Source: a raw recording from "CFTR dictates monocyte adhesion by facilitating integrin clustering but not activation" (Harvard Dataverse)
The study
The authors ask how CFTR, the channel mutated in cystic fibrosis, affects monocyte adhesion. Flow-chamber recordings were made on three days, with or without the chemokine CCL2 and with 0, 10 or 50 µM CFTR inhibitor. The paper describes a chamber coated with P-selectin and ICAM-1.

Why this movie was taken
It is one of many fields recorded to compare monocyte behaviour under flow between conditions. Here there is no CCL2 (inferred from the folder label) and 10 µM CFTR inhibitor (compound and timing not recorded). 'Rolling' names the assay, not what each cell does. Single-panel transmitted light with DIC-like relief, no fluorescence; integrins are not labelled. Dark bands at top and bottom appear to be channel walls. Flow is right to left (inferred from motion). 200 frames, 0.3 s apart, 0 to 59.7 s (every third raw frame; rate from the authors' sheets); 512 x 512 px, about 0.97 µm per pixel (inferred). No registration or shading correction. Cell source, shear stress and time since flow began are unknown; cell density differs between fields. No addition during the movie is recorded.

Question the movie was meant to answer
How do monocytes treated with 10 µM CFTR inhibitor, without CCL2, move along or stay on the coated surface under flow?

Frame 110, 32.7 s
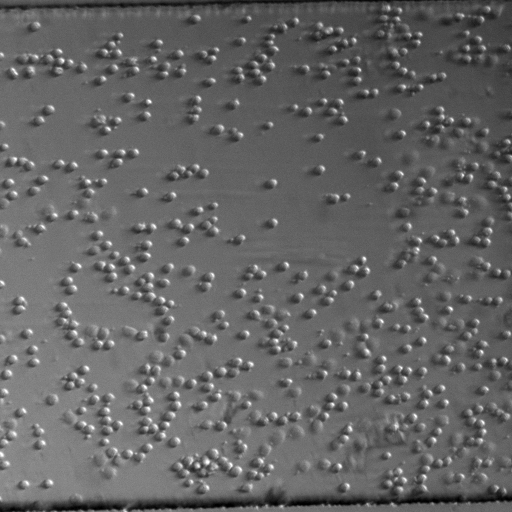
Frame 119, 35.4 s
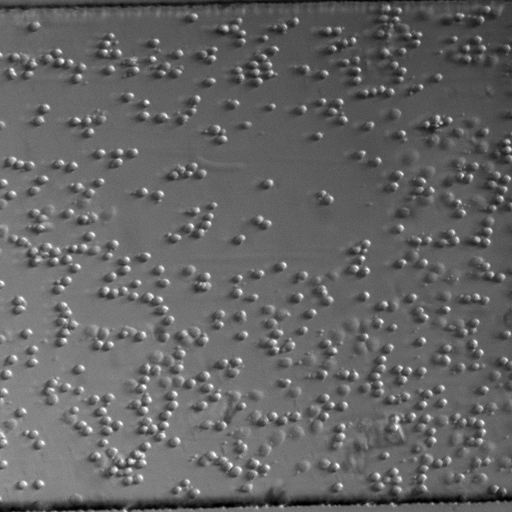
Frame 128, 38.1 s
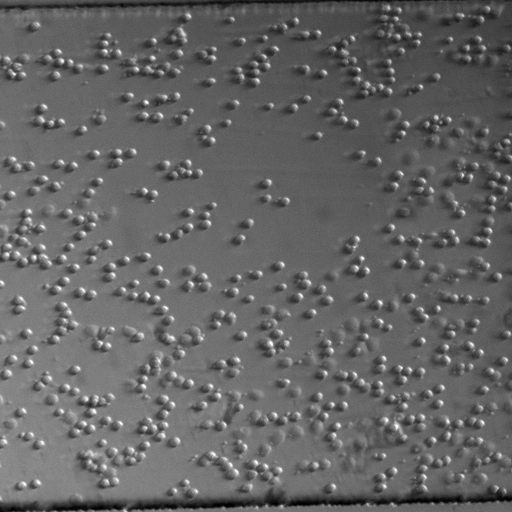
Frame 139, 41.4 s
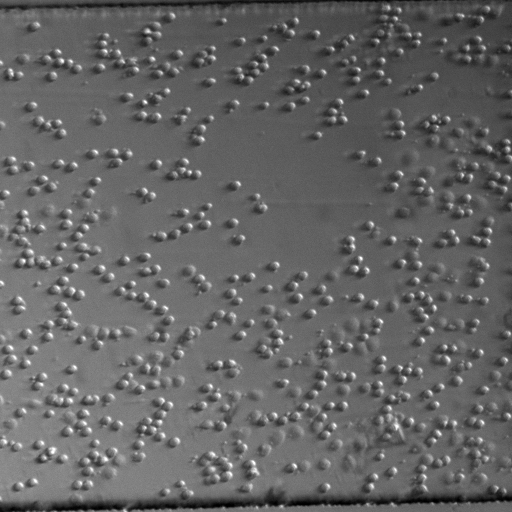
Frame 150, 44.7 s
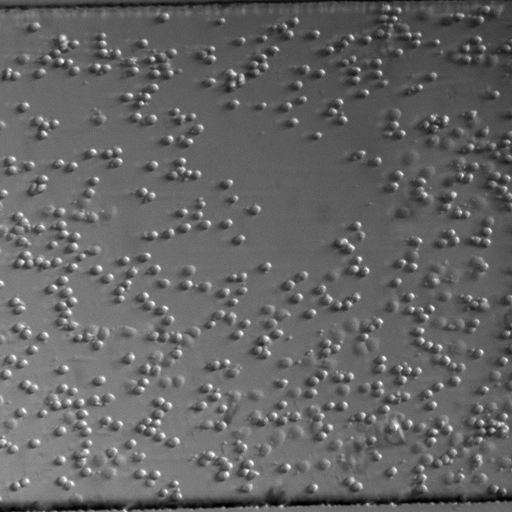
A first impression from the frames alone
Single-file chains lying across the flow hold for tens of seconds, while compact knots lurch within seconds. Seen in frames: a trio of held cells gains neighbours between about 30.6 and 35.4 s and becomes a column roughly one cell thick, standing across the flow. Its core stays in place to the last frame and links to a neighbouring row. An oblique chain below it also persists from about 49 s to the end. Compact knots in the same area tighten, slide tens of micrometres and reopen. Established knowledge: leukocyte strings made by secondary capture are often described as running along the flow. Inference: in a single-file chain nearly every cell touches the wall, so drag per bonded cell is low; in a knot few cells are bonded. Newcomers may also wedge into the side pockets of a chain and extend it sideways. Aggregate shape, rather than activation state, may then set how long a group lasts.

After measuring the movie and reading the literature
Chains of monocytes did not clearly outlast knots
A one-cell-wide row of monocytes across the flow does keep a fixed core of four cells, but three of the four were already stuck when filming began, and among cells that could be followed, chains were not shown to last longer than compact groups.

The test that would settle this, whether cells leave dense knots or merely escape the tracker there, was not done. Within that limit, the proposed rule that shape sets how long a group lasts is not supported.

The column is real. In the downstream lower half, a trio gains three neighbours at about 30-32 s and forms a row across the flow; four of its six cells stay to the end. The oblique chain was checked from frame 160 only.

Its history speaks against the interpretation. The trio stood in the same place in every frame viewed from the first. The newcomers came out of a compact knot on the neighbouring pale discs and lodged beside it. All three old holders stayed; two of the three newcomers left. One column shows only that the reader's own refuting case, a chain built on long-term holders, applies here.

Groups of 4-9 cells were then compared in six movies. By tracked displacement over 6 s, 0.291 of chain members (142 group-snapshots) and 0.276 of knot members (46) moved in main; 0.291 (142) and 0.339 (31) in field 5, with overlapping intervals. Knots moved more in only 1 of 6 movies. But lost tracks are commoner in knots in all six, and if every loss is a departure, knots do worse in 4 of 6, by about 0.54 to 0.40 in main.

Holding history does predict lasting: 0.228 of end-of-chain cells in main held under 5 s move, against 0.029 of those held over 20 s. At matched hold time, chain-middle cells differ neither from compact cells (+0.011, -0.017 to 0.042 in main) nor from isolated cells (+0.005, -0.012 to 0.023); field 5 agrees. With losses counted, held compact cells again do worse in 5 of 6 movies, so a modest shape effect in dense knots remains possible.

The best reading is that already held cells act as posts on which rollers pile up. Why they hold, and which cells touch the wall, cannot be seen.

Excerpting matters. The first reader saw selected still frames, which favour static rows; only every third raw frame was tracked, so quick jumps can split tracks. The view is a projection, so stacked cells in knots overlap. DIC relief biases pair angles, which is why a slight excess of side-by-side contacts gets little weight. None of these could create the stationary column.

The source paper could not be opened. The nearest paper read, PMC3281875, shows drag falling on a cell interacting with an adherent one; it compares no group shapes in the passages read.

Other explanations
1. Single-file shape lowers drag per bonded cell and prolongs holding (first reader). For: the column; more lost tracks in knots. Against: no matched difference in tracked displacement, isolated cells hold as well as chain middles, and 2 of 3 newcomers left this chain. About 10%.
2. Selection by eye: a static column stays recognisable across still frames; a knot is noticed while rollers pass through. For: knots in main had fewer held members (0.47 vs 0.59); one knot was seen dispersing as rollers crossed pale discs. Not tested separately. About 60% as a contributor, compatible with the main explanation.
3. DIC relief makes oblique rows look continuous. For: the detector finds 0.48-0.70 of expected moving contact pairs on that axis. Against: it cannot create a stationary column whose cells resolve singly. Unlikely.
4. Lying across the flow stabilises a chain. Against in main: chains steeper than 60 degrees move more (0.308, N=54) than those within 30 degrees of flow (0.182, N=30); field 5 slightly the other way (0.284, N=81, vs 0.308, N=21). About 5%.
5. Held neighbours prolong holding. For: with mostly held neighbours 0.074 moved vs 0.113 (main), 0.095 vs 0.155 (field 5). Not adjusted for hold time or place. About 15%.

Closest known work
PMC3281875 (opened, passages read) is nearest: micro-PIV and simulation of a tumour cell near an adherent neutrophil; drag on the tumour cell falls when it begins to interact. Same: an adherent cell changes drag on a neighbour and aids its capture. Differs: pairs of unlike cells; no chains, knots or lifetimes in the passages.
PMC13685610 (opened, passages read): actin cortex and integrin clustering in leukocyte adhesion, apparently by the same group. Same: monocyte arrest. Differs: nothing on group shape in the passages.
Searches returned no paper comparing chains with knots. Strings by secondary capture and hydrodynamic recruitment are recalled, not opened. Nothing is left as a new finding; the negative comparison is descriptive.

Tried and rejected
Flipped-sign templates marked gaps instead of cells; corrected before measurement. A strict edge-count definition gave only 1-4 knots per movie, so knots were redefined as at least 2 triangles and elongation below 2.5, chains as no triangle and elongation above 2.5. Tests needed and not done: hand-checking lost tracks in knots, side views of wall contact, equal-cell-number matching (the 4-6 cut still differs slightly in size and gives main 0.291 vs 0.318, field 5 0.293 vs 0.368), and lifetimes beyond 6 s. In the four mostly rolling movies no matched group test was possible: 0-2 chains and 0-1 knots were at least 75% held.

